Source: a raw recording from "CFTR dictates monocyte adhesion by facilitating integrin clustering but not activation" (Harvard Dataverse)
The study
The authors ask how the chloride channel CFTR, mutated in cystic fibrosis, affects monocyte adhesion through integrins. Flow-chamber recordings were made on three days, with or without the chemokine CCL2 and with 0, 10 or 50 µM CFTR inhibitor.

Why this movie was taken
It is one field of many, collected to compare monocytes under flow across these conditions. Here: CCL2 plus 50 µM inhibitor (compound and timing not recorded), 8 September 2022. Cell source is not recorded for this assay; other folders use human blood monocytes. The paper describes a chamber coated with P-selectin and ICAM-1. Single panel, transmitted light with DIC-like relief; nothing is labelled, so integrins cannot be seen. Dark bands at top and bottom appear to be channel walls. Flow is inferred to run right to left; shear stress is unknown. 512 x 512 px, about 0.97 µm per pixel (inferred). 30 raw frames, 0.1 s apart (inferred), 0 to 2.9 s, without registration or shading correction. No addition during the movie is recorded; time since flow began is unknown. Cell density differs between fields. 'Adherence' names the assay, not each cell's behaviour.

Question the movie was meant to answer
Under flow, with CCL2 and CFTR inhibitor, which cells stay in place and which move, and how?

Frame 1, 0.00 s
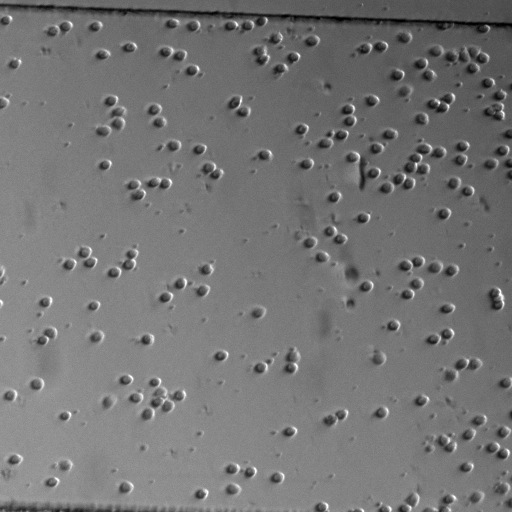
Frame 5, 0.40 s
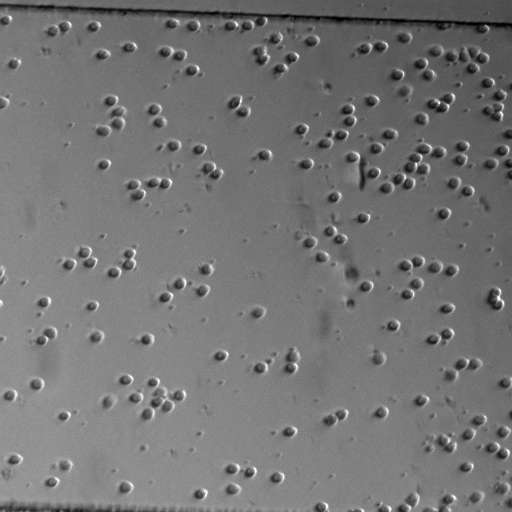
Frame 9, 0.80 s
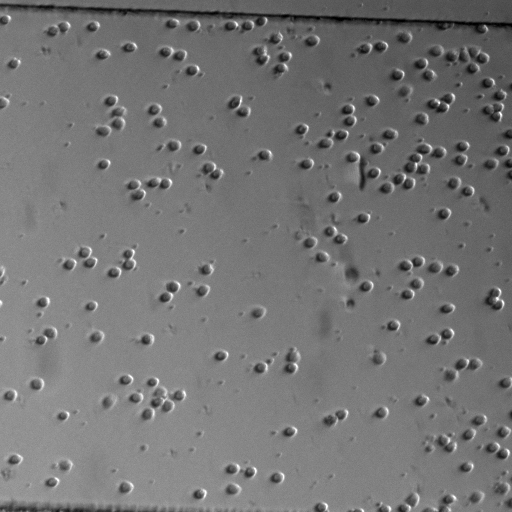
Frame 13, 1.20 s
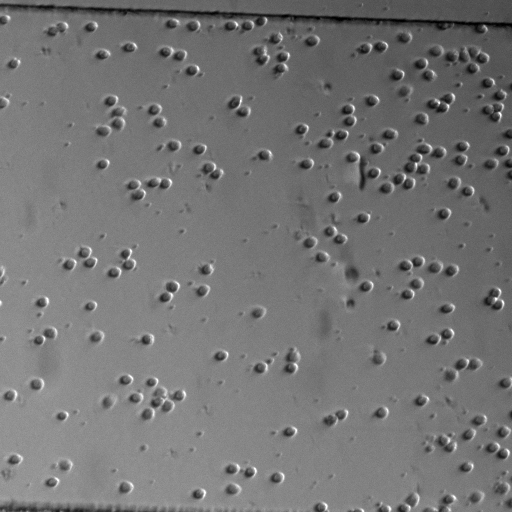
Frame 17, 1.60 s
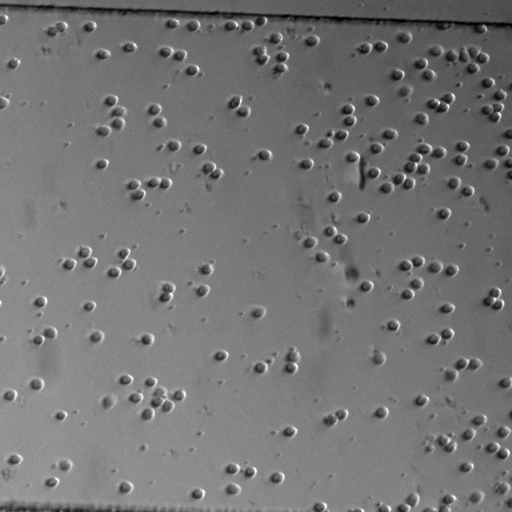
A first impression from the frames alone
Separate slow rollers share nearly the same steady speed, well apart from the held cells. At least four cells at different places advance about 6-8 µm over 2.9 s, roughly 2-3 µm/s each, and several move almost evenly from frame to frame, while neighbours of similar appearance shift by almost nothing. Rolling on few P-selectin bonds is usually jerky and variable between cells. A common slow pace suggests a distinct adhesive state, perhaps many weak bonds averaging out or partly activated integrins sharing the load. Whether the inhibitor creates this state is unknown.

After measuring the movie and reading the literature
A few monocytes roll slowly among stopped ones
In this flow-chamber field 15 of 154 tracked monocytes roll at about 2 µm/s while 138 stay put, but the rollers share no single steady speed, and similar rollers make up half the cells where there is no chemokine, with or without the drug.

Monocytes on P-selectin and ICAM-1 roll until a chemokine activates their β2 integrins, and then stop. The first reader saw isolated cells creeping at 2-3 µm/s among held ones and proposed a distinct adhesive state with a common, steady pace.

The tests that claim needs went against it. I first counted some cells twice, because each has a bright and a dark side; the corrected figures follow. Fifteen of 154 cells move faster than 0.5 µm/s, over a range of 0.69-5.22 µm/s. Their four closest speeds are no closer than in equal-size draws from untreated rollers. None of the fifteen is as even as tracking would allow: the smoothest isolated ones vary by 20-29% between half-second windows, against 2% for synthetic uniform motion. Nor is the gap to the held cells established here: an exponential continuum is not rejected (P=0.19). It is rejected in both CCL2-free fields (P=0.0006 and 0.004), but not in the three other CCL2 fields.

What remains is plain. The frame is stable, 138 of 154 cells are held, and the isolated cells the reader picked do advance 6-8 µm.

Such movers need neither drug nor chemokine: they are 48 of 96 cells in the vehicle field and 20 of 40 with inhibitor alone, but 10 of 432 with CCL2 and 15/154, 5/371 and 6/166 with CCL2 plus inhibitor. Main-movie movers do not differ detectably from vehicle movers in speed (p=0.80) or unevenness (p=0.58). Other CCL2 fields fit less neatly: their few movers are more erratic in two of three, and speed comparisons are borderline. The most economical reading is residual slow rolling by cells CCL2 has not arrested. That P-selectin and integrin bonds carry it, and that cells roll rather than slide, is untested.

Apparent evenness has a duller source. A jumping cell appears as a ghosted double image in one frame, so short steps are blended by the camera or recording; 0.1-s sampling and a 3-s excerpt also hide stops. Being isolated goes with steadiness here (rho -0.66), but the sign reverses in another field and it is absent in vehicle.

The nearest paper opened, PMC8417109, shows slow rolling and chemokine-triggered arrest of neutrophil-like cells on the same kind of coating; PMC4928115 shows uneven rolling with microjumps. The source paper could not be read; its record indicates that rolling and adherence were its readouts. Nothing new is left beyond the condition. Single control fields, unequal density and unknown shear prevent any claim about the inhibitor.

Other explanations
1) A distinct adhesive state with a common creep speed, made by inhibitor or CCL2: about 3%. For: four isolated cells at 2.1-2.7 µm/s; random foursomes of vehicle rollers match this 1.8% of the time (computed before duplicates were removed), but the four were hand-picked. Against: broad speeds, the tightest-four test, similar movers without CCL2 or drug.
2) Isolated cells look steadier because crowded ones meet neighbours: about 30% as a contributor here. For: CV against nearest-neighbour distance rho -0.66, p=0.008, n=15; also -0.90, p=0.037 in CCL2+50 f8 (n=5). Against: +0.89, p=0.019 in CCL2+50 f9 (n=6), and none in CCL2 (-0.31), vehicle (0.02), NA+50 (0.19). The earlier -0.82 used duplicated cells and is withdrawn.
3) Imaging averages out steps: likely contributor to apparent smoothness. A jumping cell appears as a ghosted double image in frame 8, so steps shorter than about one frame are blended.
4) Drift or tracker error as the source of motion: <2%.
5) A different cell type rolls: about 10%. A coarse size measure shows no difference (duplicate-containing set); no marker.
6) Sliding, not rolling: not excluded; rotation is unresolved.

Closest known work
Nearest, PMC8417109 (passages opened): neutrophil-like cells on P-selectin+ICAM-1 with or without CXCL1; hardly any adhesion without chemokine, arrest with it, and integrin-mediated slow rolling. Same: coating type, chemokine-dependent arrest, slow rollers. Differs: mouse Hoxb8 neutrophils, genetic mutants, no CFTR inhibitor; here half the vehicle cells are already held.
PMC9692129 (passages opened): neutrophils on P-selectin with or without ICAM-1; states that β2 integrins serve slow rolling and firm adhesion. Framework the same; readout differs.
PMC4928115 (passages opened): neutrophils roll at 5.2 µm/s on P-selectin alone with microjumps at tether breaks. Same: uneven few-µm/s rolling; differs: no ICAM-1, high shear.
PMC8280113 (passages opened): tethers and slings stabilise slow rolling; leukemic cells on E-selectin.
PMC13685610 (passages opened): same group's later monocyte paper; no roller-speed comparison in the passages read.
PMC9564206 (abstract only): review of β2 integrins in slow rolling.
Left as new: nothing beyond the condition (CFTR-inhibited monocytes).

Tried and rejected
My own first count and pair reading (double detection; replaced). Common-speed class: tightest-four test negative. Two populations in this movie: continuum test P=0.19, though positive in both CCL2-free fields. Smoother rolling with CCL2+inhibitor: p=0.58 vs vehicle. Isolation as a general cause: opposite signs between fields (all). Smaller movers: no difference, coarse measure. Drift: excluded. Ten literature searches found no roller-speed data for CFTR-inhibited monocytes. Not runnable here: blocking antibodies, matched shear, longer clips of these cells.

